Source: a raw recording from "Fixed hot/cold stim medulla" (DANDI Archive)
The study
Live larval zebrafish are imaged by two-photon microscopy while the water flowing past them is warmed and cooled, to ask how medulla neurons represent hot and cold.

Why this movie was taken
It is one of many; optical planes were recorded one after another, each during its own run of the same roughly 18 min sequence. It was not chosen for what it shows and may be uneventful. This is fish 72, 5 days old, nac -/-; Elavl3-H2B:GCaMP6s, plane index 17, aimed at the medulla; neighbouring regions may be included. H2B:GCaMP6s labels neuronal nuclei: each small spot is a nucleus, brighter when its neuron is active. Single grey panel, 0-1068 s, 171 frames, each a 6.3 s average (15 raw frames), so faster changes are blurred. Pixels 0.893 µm; 1.3 px smoothing, fixed contrast, no motion or bleaching correction; speckle is noise, focus can drift, and the picture may be rotated or mirrored. Approximate water temperature: 24.5 °C; cools 33-81 s to 19.6; warms 81-107 s to 24.3, 138-163 s to 29.2, 198-228 s to 32.7; cools 319-413 s to 19.7; warms 500-545 s to 24.2, 628-664 s to 31.2; cools 733-814 s to 25.5, 870-922 s to 19.3; warms 981-1009 s to 27.3; cools 1024-1053 s to 25.5; warms to 28.5 at 1068 s.

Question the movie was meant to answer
Does nuclear calcium signal in this plane change with water temperature, and if so where and when?

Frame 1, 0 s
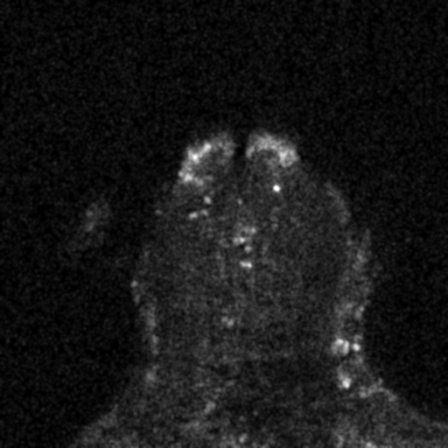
This is the living hindbrain of a 5-day-old zebrafish, where signals about skin temperature become signals that can steer swimming. In other larval work, trigeminal neurons innervating the head skin detect heat and project into the hindbrain. There, separate neuron types follow warming, cooling or absolute temperature, and their outputs bias motor circuits. The experiment warms and cools the water to ask whether neurons in this plane do the same. H2B:GCaMP6s reports calcium entering the nucleus after firing. It is slow, so it follows sustained activity better than single spikes.

The fish is now at its 24.5 °C baseline, before the first cooling at 33 s. Neurons are packed into two bright-rimmed lobes flanking a midline cleft. In shallower planes of this dataset the hindbrain narrows toward the spinal cord at this end and meets the midbrain at the other, so the lobes are probably caudal, where a tilted plane leaves the ventral medulla. Ahead of them the tissue is dim, with only scattered bright nuclei near the midline and to either side. This suggests a ventral level rich in neuropil, where cell bodies are sparse. Larger, rounder bright cells along one rostral flank probably belong to a cranial sensory ganglion; their absence opposite could reflect tilt.

One frame cannot separate active neurons from those that simply express more indicator, so these nuclei serve as the baseline for the temperature steps.

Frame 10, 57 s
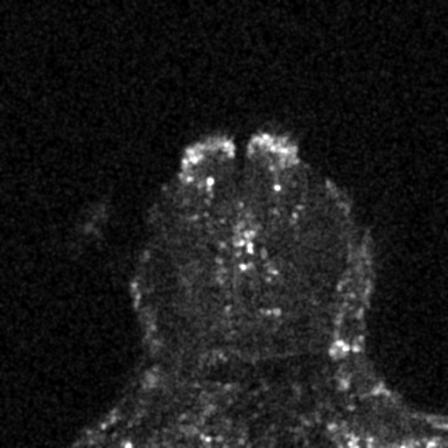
Some medulla neurons are probably responding to the cooling, which has run since 33 s and brought the water to about 22 °C. At the rostral end of the midline cluster, a few nuclei hold steady through 50 s and are about half as bright again by 57 s. A group beside them gains signal gradually from 44 s and has roughly doubled by 57 s. This staggered rise would fit neurons whose firing builds as the temperature falls, with slow nuclear calcium lagging behind.

Tissue movement is the main rival, but most of it came earlier. In the first 19 s, before any cooling, the caudal lobes shift by about 3 µm, while a nucleus ahead of one lobe fades, later returning by 38 s. Between 38 and 57 s the lobes move only about 1 µm while the midline nuclei brighten. The late midline rise is therefore the stronger candidate; reversal on rewarming and recurrence at the next cooling would support it.

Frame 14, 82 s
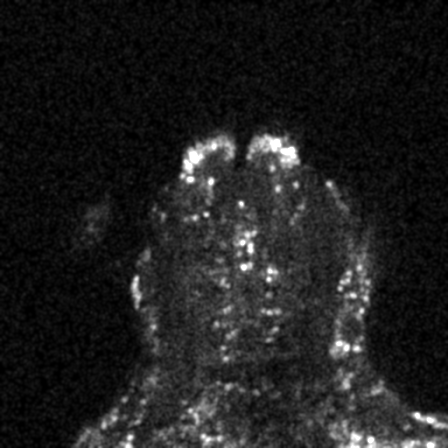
Cold is probably now recruiting many neurons on both sides of the brain as the water reaches its low near 19.6 °C. Nuclei in two columns flanking the rostral midline emerge mainly from 63-69 s. A solitary nucleus just behind the midline cluster is clear by 63 s, and the group beside the cluster is about five times its starting brightness by 75 s. Cells along both flanks, probably in cranial sensory ganglia, and nuclei ahead of the hindbrain join them. Most reach half of their rise between about 22 and 21 °C, and mean signal across the tissue grows by nearly half.

The caudal lobes shift only about 1 µm between 57 and 82 s, so a wholesale exchange of cells through the plane is unlikely to explain this. In a dorsal plane of the same fish, many nuclei also brighten late in this cooling, with little change in the outline of the tissue. The flanks are a poor stationary reference, because sensory ganglion cells may themselves respond. Cold could also brighten the indicator or slow calcium clearance, so firing is likely but not proved.

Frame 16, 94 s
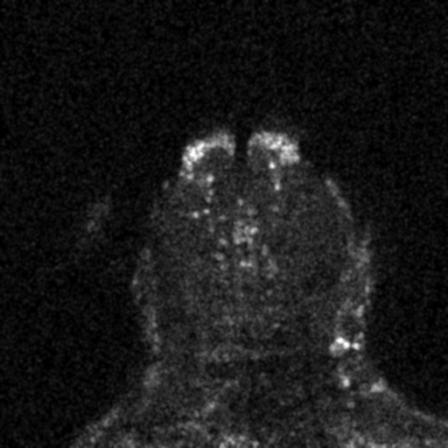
Rewarming is rapidly silencing the neurons that cooling recruited. As the water climbs from 19.7 to about 22 °C, the group beside the midline cluster loses most of its signal, both columns and the solitary nucleus fade, and the flank cells and tissue ahead of the hindbrain dim. At 57 s, at the same 22 °C but during cooling, the cluster and the group beside it were about twice as bright as they are now. The direction of change, or adaptation since then, therefore matters as well as the temperature reached.

The lobes have moved only about 2 µm since 82 s, so this loss is too large and widespread to be explained easily by movement. Some cells have probably still changed plane: the cluster becomes a finer-grained group, and the thin seam near the rostral border of the hindbrain returns. A directly temperature-sensitive indicator would dim on warming too, but by itself would not make the signal differ so much at matched temperatures.

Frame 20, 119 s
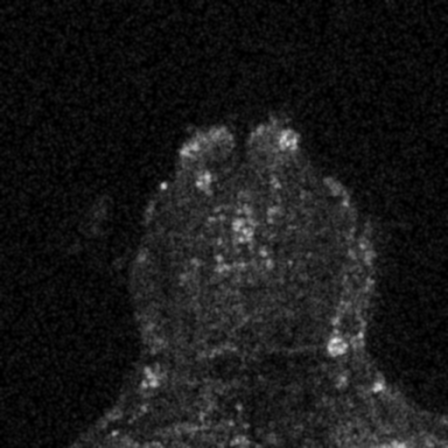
The tissue is now shifting through the focal plane as rewarming ends at 107 s and the water holds near 24.3 °C. Between 94 and 119 s the caudal edge of the lobes extends by about 8 µm. Both lobes lose signal around their rims, and by 119 s one retains mainly a compact group of nuclei at its outer corner. Ahead of the other lobe, a short chain of nuclei gives way to a tight cluster, while the off-midline row disappears. On the rostral flank, two bright cells become a rosette, and a smaller cluster now emerges on the opposite side, supporting the suggestion that a tilted plane had hidden it.

The order separates movement from the cold response: the columns, flank cells and group beside the midline cluster were already near baseline by 94-101 s, before most of this shift. Baseline temperature has not restored the original cells in the lobes, so movement probably lags the water or continues independently.

The caudal part of the midline cluster persists, though its nuclei rearrange. Its continued brightness after rewarming shows that not all of the cluster is driven by cold.

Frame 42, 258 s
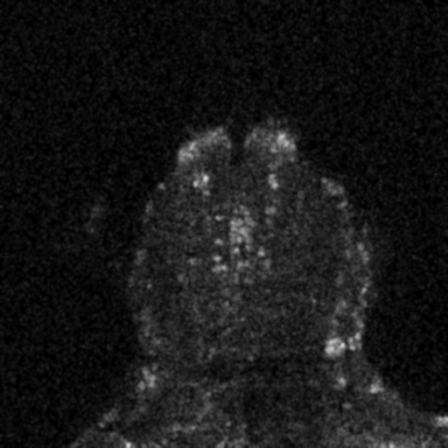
Neurons in a column on one side of the rostral midline brighten briefly, probably around an attempted movement. The column is at baseline at 207 s, more than twice as bright at 214 s, midway through the climb to 32.7 °C, already fading at 220 s and gone by 232 s. Nuclei ahead of the hindbrain brighten more on the same side than opposite. A burst this short, ending while the water is still near its hottest, does not fit a sustained heat signal. Warming may have provoked it, although the milder warming at 138-163 s did not.

Movement is still a rival: the lobes shift by about 3 µm between 207 and 214 s and again by 220 s, and nuclei sharpen along the opposite flank. A twitch could move the tissue and accompany a motor burst at once.

The lobes keep shifting by several micrometres between 144 and 258 s, even during nearly steady heat, so the tissue has not settled. The cold-recruited columns, flanks and group beside the midline cluster stay at baseline through the hot hold. Recurrence of the one-sided column during the later warming to 31.2 °C would strengthen a link with heat or with heat-evoked movement.

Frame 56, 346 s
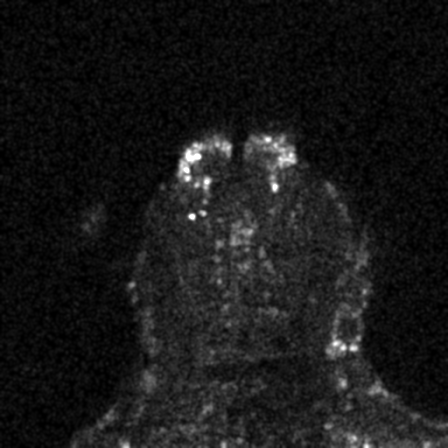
Neurons in and just ahead of both caudal lobes gain signal as cooling begins, but the tissue is also shifting, which probably explains much of it. From 314 to 346 s the caudal edge of the lobes retracts by about 5 µm. Throughout the recording so far the lobes have been bright when retracted, as at 0 and 82 s, and dim when extended, as at 119 and 232 s. The off-midline nucleus follows the same course: it was already visible by 302 s, before cooling, then strengthens and is joined by a neighbour. A response to falling temperature remains possible on top of the shift, since many lobe nuclei are brighter by 333 s.

The neurons recruited by the first cooling give no such response. The group beside the midline cluster, both columns and one flank stay at baseline as the water drops from 31 to about 28 °C, and the other flank gains only slightly. Falling temperature by itself is therefore not enough to excite them, and they may need a colder range. The midline cluster softens slightly without brightening.

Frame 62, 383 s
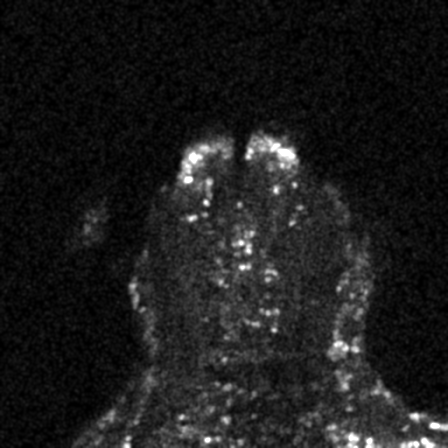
Cold is recruiting medulla neurons again, once the water falls below about 26 °C. The group beside the midline cluster starts to rise by 364 s and more than doubles its starting brightness by 377 s. The rostral nuclei of the cluster brighten by 383 s, near 23.4 °C, and the solitary nucleus behind it appears at the same time. Nuclei beside the rostral midline join from 371 s, mostly on one side, and flank cells begin to sharpen. The earlier fall from 31 to 27 °C left nearly all of these cells at baseline, so cold itself, or cooling within a cold range, matters more than the drop alone.

Movement explains little of this recruitment, because the lobes shift by less than 1 µm between 352 and 377 s. Two nuclei off the midline on the opposite side to the bright pair also emerge from 358-364 s. The bright off-midline pair behaves differently: it peaks at 364 s and then dims as cooling continues, so it is not simply driven by cold.

The lobes stay bright, but a chain ahead of one fades and a bright nucleus ahead of the other dims before cooling ends, so those cells may adapt or leave the plane.

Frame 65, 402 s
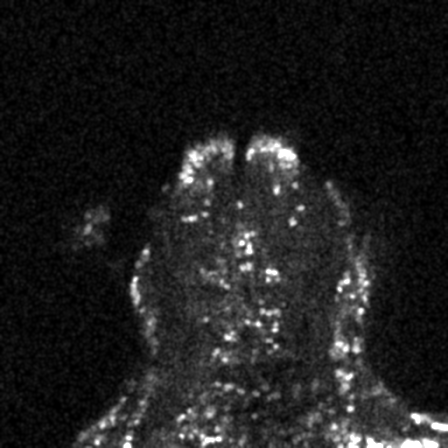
The cold response is spreading to both sides as cooling continues toward about 21 °C. On the side that appeared first, the column beside the rostral midline gains nuclei farther rostrally by 396-402 s and reaches about three times its warm brightness; the opposite column, sparse at 383 s, fills in from 390 s on. The group beside the midline cluster is now about six times its warm level. Cells in both flanks and nuclei ahead of the hindbrain brighten sharply over the same seconds. Recruitment is therefore gradual and bilateral, and it reaches probable sensory ganglia as well as the hindbrain.

The lobes keep their position to within about 1 µm from 390 to 402 s, and the midline cluster keeps the same arrangement, so movement explains little of this. The midline cells, columns and flanks again pass half of their rise at about 23-20 °C, as in the first cooling, although this cooling began from 31 rather than 24.5 °C. A cold range thus fits better than a fixed size of drop. If the cells also adapt, they should fade during the 19.7 °C hold.

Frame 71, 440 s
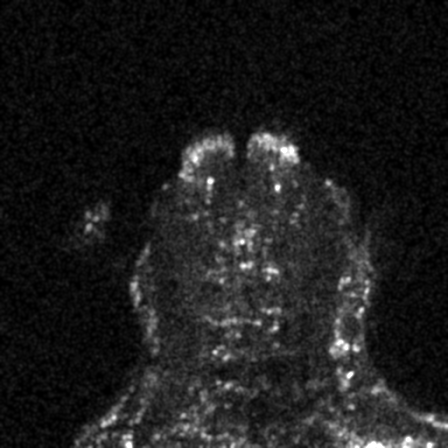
The neurons recruited during cooling lose signal once the water settles near 19.7 °C, as cells that respond to cold and then adapt would. The flank cells decline first, by about a quarter or less in the 12 s to 427 s and by about half by 440 s. The group beside the midline cluster, the solitary nucleus and the rostral nuclei of the cluster hold until 427 s and then weaken by 440 s, the solitary nucleus most. Mean signal across the tissue falls by about a fifth while the water stays cold or cools slightly further. An indicator that is simply brighter in the cold would not fade in this way.

Movement contributes later: the lobes shift by less than 1 µm until 427 s, then by about 3 µm by 440 s. A transverse row of nuclei joins up across the rostral midline from 421 s, and a nucleus ahead of one lobe brightens by 440 s, so some cells have probably changed plane. The early flank decline precedes most of that shift, which favours adaptation, although slow calcium decay may set its pace.

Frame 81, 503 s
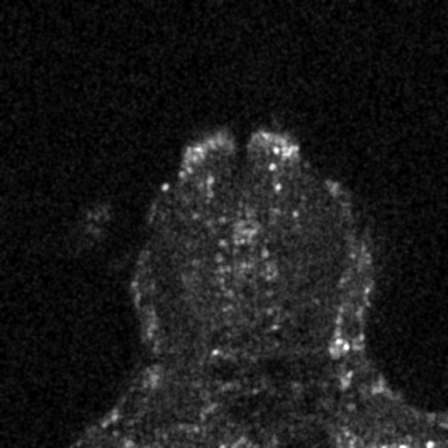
The cold response adapts but does not vanish while the water stays near 19 °C. The group beside the midline cluster falls steadily to about half of its 440 s brightness by 503 s, yet stays about twice its warm level; the columns and one flank also remain above it. The rostral nuclei of the cluster fade more fully, and bright ones remain through 471 s before merging into a dimmer, finer-grained group. A large transient plus a smaller sustained response to cold would explain this. Slow movement may add to the decline, since the lobes shift by about 2 µm over the minute and the transverse row breaks apart between 452 and 459 s.

Ahead of one lobe, a bright nucleus holds until 484 s and then fades. In and ahead of the other lobe, two nuclei gain signal from 490 s. A cell at the outer margin beside the first lobe brightens from about 452 s. These changes begin before warming starts at 500 s, so heating cannot have triggered them; spontaneous firing, a delayed effect of cold or cells entering the plane could.

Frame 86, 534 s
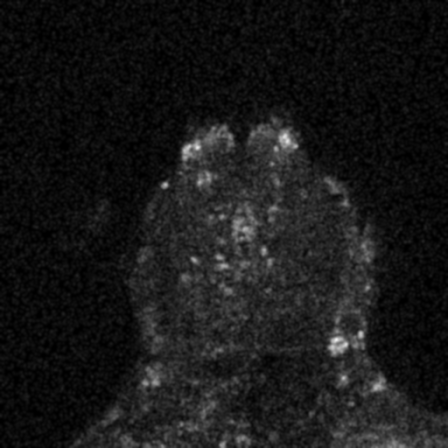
Warming ends the remaining cold response, and the tissue then shifts as it did in the first rewarming. By 515 s, at about 20 °C, the group beside the midline cluster has lost most of its excess signal and the flank cells have dimmed, while the lobes have moved less than 1 µm. From 515 to 528 s the lobes' edge then extends by about 4 µm. The short chain ahead of one lobe gives way to a tight cluster by 528 s, both lobes keep their brightest nuclei at their outer corners, the flank's bright cells form a rosette and a cluster strengthens opposite. This recurrence makes independent slow drift less likely as the cause of those changes.

Ahead of and within the other lobe, nuclei lose signal in order from rostral to caudal: the first by 515 s, the next by 528 s and one within the lobe by 534 s. A tilted plane sweeping caudally would explain this more simply than warming silencing each neuron in turn.

A matched pair flanking the rostral midline emerges at 515-521 s, is bright until 528 s and fades at 534 s while warming continues. A brief warming-onset response is possible, but the tissue is moving then, so passage through focus is equally likely. The midline cluster changes little.

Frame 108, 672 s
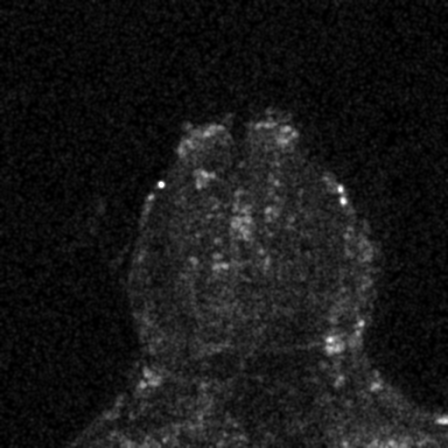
The one-sided column beside the rostral midline fires again, probably around another attempted movement. During warming from 628 s it is at baseline at 647 s, brightens at 653 s, peaks at 660 s near 30 °C and is gone by 666 s. Nuclei ahead of the hindbrain brighten more on the same side, and a nucleus lateral to the column flashes too. This repeats the 214 s event, again during warming near 30 °C. The lobes extend by about 6 µm between 647 and 660 s, so a twitch or roll may contribute. The midline cluster gives no sustained heat response.

During the preceding 24.2 °C hold, single neurons give the clearest activity. The same lateral nucleus, already visible at 534 s, peaks near 559 s and fades between 578 and 628 s, while its close neighbours largely keep their arrangement. At 119 and 672 s, with the lobes in similar positions, it is only about a third as bright, so activity is likely at the peak, though the later fade overlaps a shift of the tissue. One nucleus in the opposite lobe is bright at 578-603 s, well after warming stopped.

Cells on one outer margin brighten intensely by 647 s, possibly with warming, but a cell on the opposite margin was bright from before warming, so heat cannot explain both.

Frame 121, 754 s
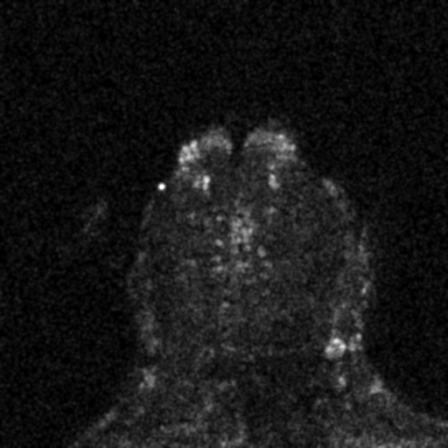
Slow movement dominates the hot hold and probably runs on into the first part of the new cooling. At a steady 31.2 °C, between 666 and 716 s, the lobes' caudal edge retracts by about 8 µm, the medial rims refill and the flank ring reopens. The tissue therefore keeps moving long after the water has stopped changing. The intense cells on one outer margin fade by 697 s at steady heat, so they do not report sustained warmth.

Cooling onset may excite a few neurons in and ahead of the lobes. By 741 s, about 8 s after the water starts falling from 31.2 °C, one nucleus ahead of a lobe flares, a pair ahead of the other is bright, and nuclei at one lobe's outer corner gain signal, while the midline cluster and flanks change little. Both groups were already visible at 716 s, however, and the lobes are still retracting, so cells drifting into focus could add to or explain this step.

The cells recruited by the earlier coolings remain at baseline, as expected if they need water colder than about 25 °C.

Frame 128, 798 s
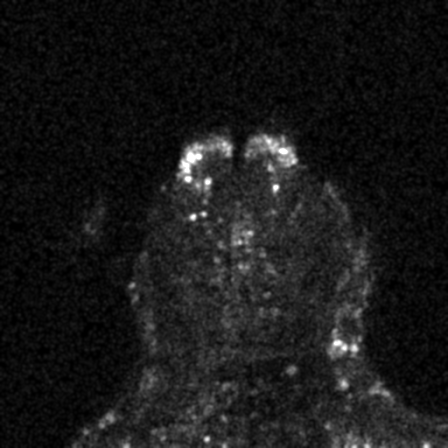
Two neurons off the midline and both lobes gain signal as the water cools from about 30 to 26.6 °C, but a shift of the tissue is at least as likely a cause as falling temperature. The pair is barely visible at 754 s, dim at 760-766 s and bright from 779 to 798 s, while the lobes' caudal edge retracts by about 4 µm. A similar pair emerged with a similar retraction in the second cooling, and nuclei at the same place were visible at 0-6 s, at a steady 24.5 °C, when the lobes were also retracted. Some response to cooling remains possible, because the midline cluster changes little between 766 and 779 s. A bright nucleus ahead of one lobe persists.

The contrast with the cold-recruited cells is informative. The lobes have almost reached the position they held during the second cooling's surge, yet the group beside the midline cluster and both columns stay at baseline, and the flanks hardly brighten. Tissue position alone therefore does not bring those cells into view; they probably need colder water.

A bright cell at one outer margin fades steadily through this cooling.

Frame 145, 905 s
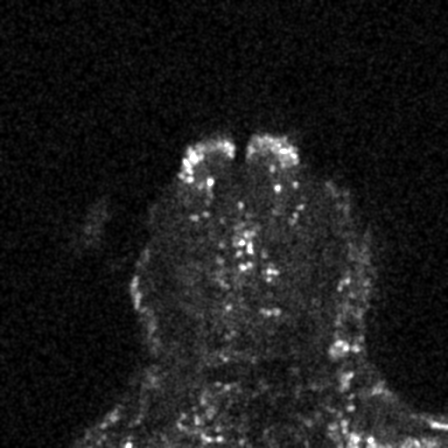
Cold recruits midline medulla neurons again, for the third time, once the water drops below about 24 °C. Rostral nuclei of the midline cluster gain signal by 886 s, 16 s into the new cooling. By 905 s, near 21 °C, they are much brighter, joined by the solitary nucleus behind, the group beside the cluster and a row beside the rostral midline. Flank cells and nuclei ahead of the hindbrain rise with them. The cells pass half of their rise at about 21 °C, close to the earlier coolings, whereas the previous cooling stopped at 25.5 °C and left them almost unchanged.

Movement is a weak explanation for this surge: at 804-823 s the lobes occupied nearly the same position as at 898-905 s, but these cells were then dark. A cold threshold, with some adaptation, therefore fits better.

The off-midline pair fades between 823 and 861 s, after cooling stops and while the lobes shift back by about 2 µm. It stays much dimmer in the new cooling, so neither cold nor falling temperature controls it simply. Ahead of one lobe, a nucleus dims at 817 s and later recovers at nearly steady temperature, so cooling does not control it alone.

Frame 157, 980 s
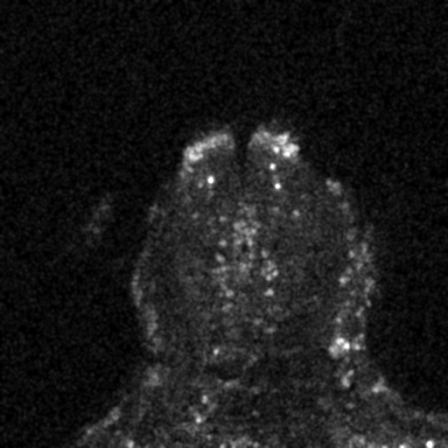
Midline medulla neurons again lose signal soon after the temperature stops falling, but neighbouring cells keep theirs longer. The rostral nuclei of the midline cluster and the solitary nucleus behind it hold until 930 s, 8 s after the water reaches 19.3 °C, dim by 942 s, and by 955 s the cluster is a finer-grained group. The group beside the cluster keeps about two thirds of its peak through 967 s, and the columns keep nearly all of theirs. Fast-adapting and more sustained responses to cold could account for the difference. The lobes shift by about 3 µm over this period, so some cluster cells may also have left the plane, but a general loss of focus would not spare the columns beside them.

Warming starts slowly at 971 s, and by 980 s the group beside the cluster, the flanks and, more weakly, the columns are already losing signal. A small rise in temperature may therefore be enough to end the sustained part.

Late in the cold, a cell at one outer margin brightens at 955-967 s, and two nuclei ahead of one lobe are bright by 980 s. A similar sequence preceded warming at 500 s, so a delayed effect of cold, neural or mechanical, is more likely than spontaneous firing.

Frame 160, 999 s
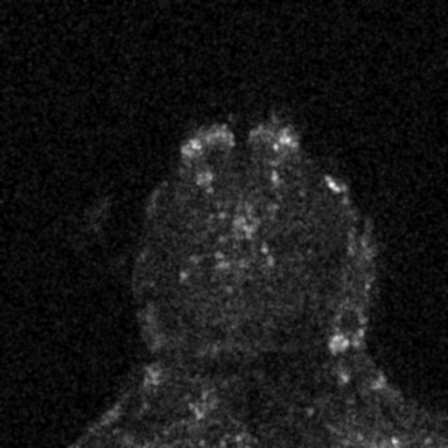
Warming silences what remained of the cold response, and the tissue then repeats its earlier rewarming shift. By 993 s, at about 22.6 °C, the group beside the midline cluster, the columns and the flank cells are back near their warm baseline, when the lobes have moved only about 2 µm. By 999 s the lobes have extended by a further 4 µm. Ahead of one lobe, a single bright nucleus splits into a pair by 993 s and gives way to a compact group by 999 s, much as in the first two rewarmings. Ahead of the other, two separate nuclei become a streak and then a single spot.

The matched pair flanking the rostral midline sharpens by 986 s and fades by 999 s while warming continues. Its recurrence strengthens the possible warming-onset response seen at 515-534 s, but one member was already visible before warming, and passage through focus could also recur.

Cells at one outer margin brighten about threefold at 993 s, about 12 s into the fast warming, then dim. Cells at the same margin also brightened at 528 and 647 s, during earlier warmings. They may be sensory ganglion neurons responding to warming, or superficial cells tilted into the plane. The midline cluster keeps its place but softens, giving no sign of heat-driven activation.

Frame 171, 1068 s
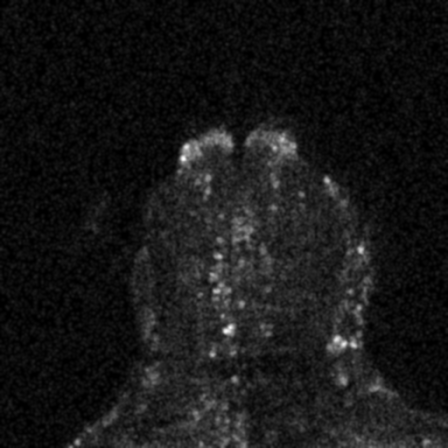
The column of neurons on one side of the rostral midline fires for the third time, as the water warms again from 25.5 to 28.5 °C. It is at baseline at 1062 s, but by 1068 s runs from beside the midline cluster to the rostral end of the hindbrain, with only dim counterparts opposite. Nuclei ahead of the hindbrain brighten mainly on the same side. Like the events at 214 and 660 s, it comes on within seconds during warming, but here the water stays below 29 °C, so there is no fixed threshold near that temperature. A burst around a swim attempt, made more likely by warming, fits best. The lobes shift about 2 µm and opposite flank nuclei sharpen, so a brief roll remains possible, and the recording ends before the column's duration can be seen.

During cooling from 1024 s, the lobes refill and brighten by 1055 s as their caudal edge retracts by about 10 µm, so movement probably explains this. The midline cells, columns and flanks do not surge, which supports their needing colder water than 25.5 °C.

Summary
In other larval work, heat-sensitive trigeminal neurons in the head skin feed hindbrain neurons that follow temperature or its changes and bias swimming. This plane probably crosses ventral hindbrain rich in neuropil. It has two lobes at the caudal end, a midline cluster, paired columns toward the rostral end, and flanking cells that probably belong to cranial sensory ganglia.

When the water falls below about 24 °C, nuclei at the rostral end of the midline cluster, a group beside it, the columns, the flanks and tissue ahead of the hindbrain brighten on both sides. They do so in all three deep coolings, passing half of their rise between about 23 and 20 °C whether cooling began near 24 or 31 °C. They fade during constant cold, at different rates, and are silenced within about 10-20 s of renewed fast warming. Cooling that stopped at 25.5 °C hardly affects them.

The tissue also moves by roughly 10 µm or more, lagging the water. Brightness of the lobes and the off-midline pair follows this movement closely, so their apparent responses to falling temperature are insecure.

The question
Probably yes for cold. At matched lobe positions, the cold-recruited cells are about two to four times brighter in falling cold than in warmer water, and they fade in rewarming before most of the tissue shift. A dorsal plane of the same fish and a deep plane of another fish also brighten in each deep cooling, near 21 °C, and fade in constant cold. The response is strongest late in cooling, at 69-82, 390-427 and 905-930 s, with a smaller sustained part in some cells until rewarming.

Direct effects of temperature on the indicator, slower calcium clearance in the cold and small changes of depth cannot be fully excluded. The fading at constant cold argues against indicator brightness alone. No convincing sustained heat response appears.

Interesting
1. A one-sided column beside the rostral midline brightens briefly at 214, 653-660 and 1068 s, each time during warming, with tissue ahead of it on the same side. It could contain premotor neurons active in an attempted turn that heat makes more likely. Confidence is moderate that it is activity and low that it is motor, because a roll could expose one column. Recording tail motor nerves with fast volumetric imaging would separate these.

2. The flank cells join the cold response. If they are trigeminal or other cranial sensory neurons, the plane may show both the input and its targets; in vertebrates the trigeminal nerve carries temperature from the face and head (PMC9953625). Confidence in a cold response is moderate, in identity low. Atlas registration, or silencing the ganglion while imaging the columns, would test this.

3. One nucleus lateral to the rostral midline peaks near 559 s at steady 24.2 °C and flashes again with the column at 660 s. It may fire spontaneously or with movement. Confidence in activity is moderate; its link to temperature is weak. Repeated identical steps, interleaved with constant-temperature trials and with a calcium-insensitive nuclear marker to track depth, would test it.

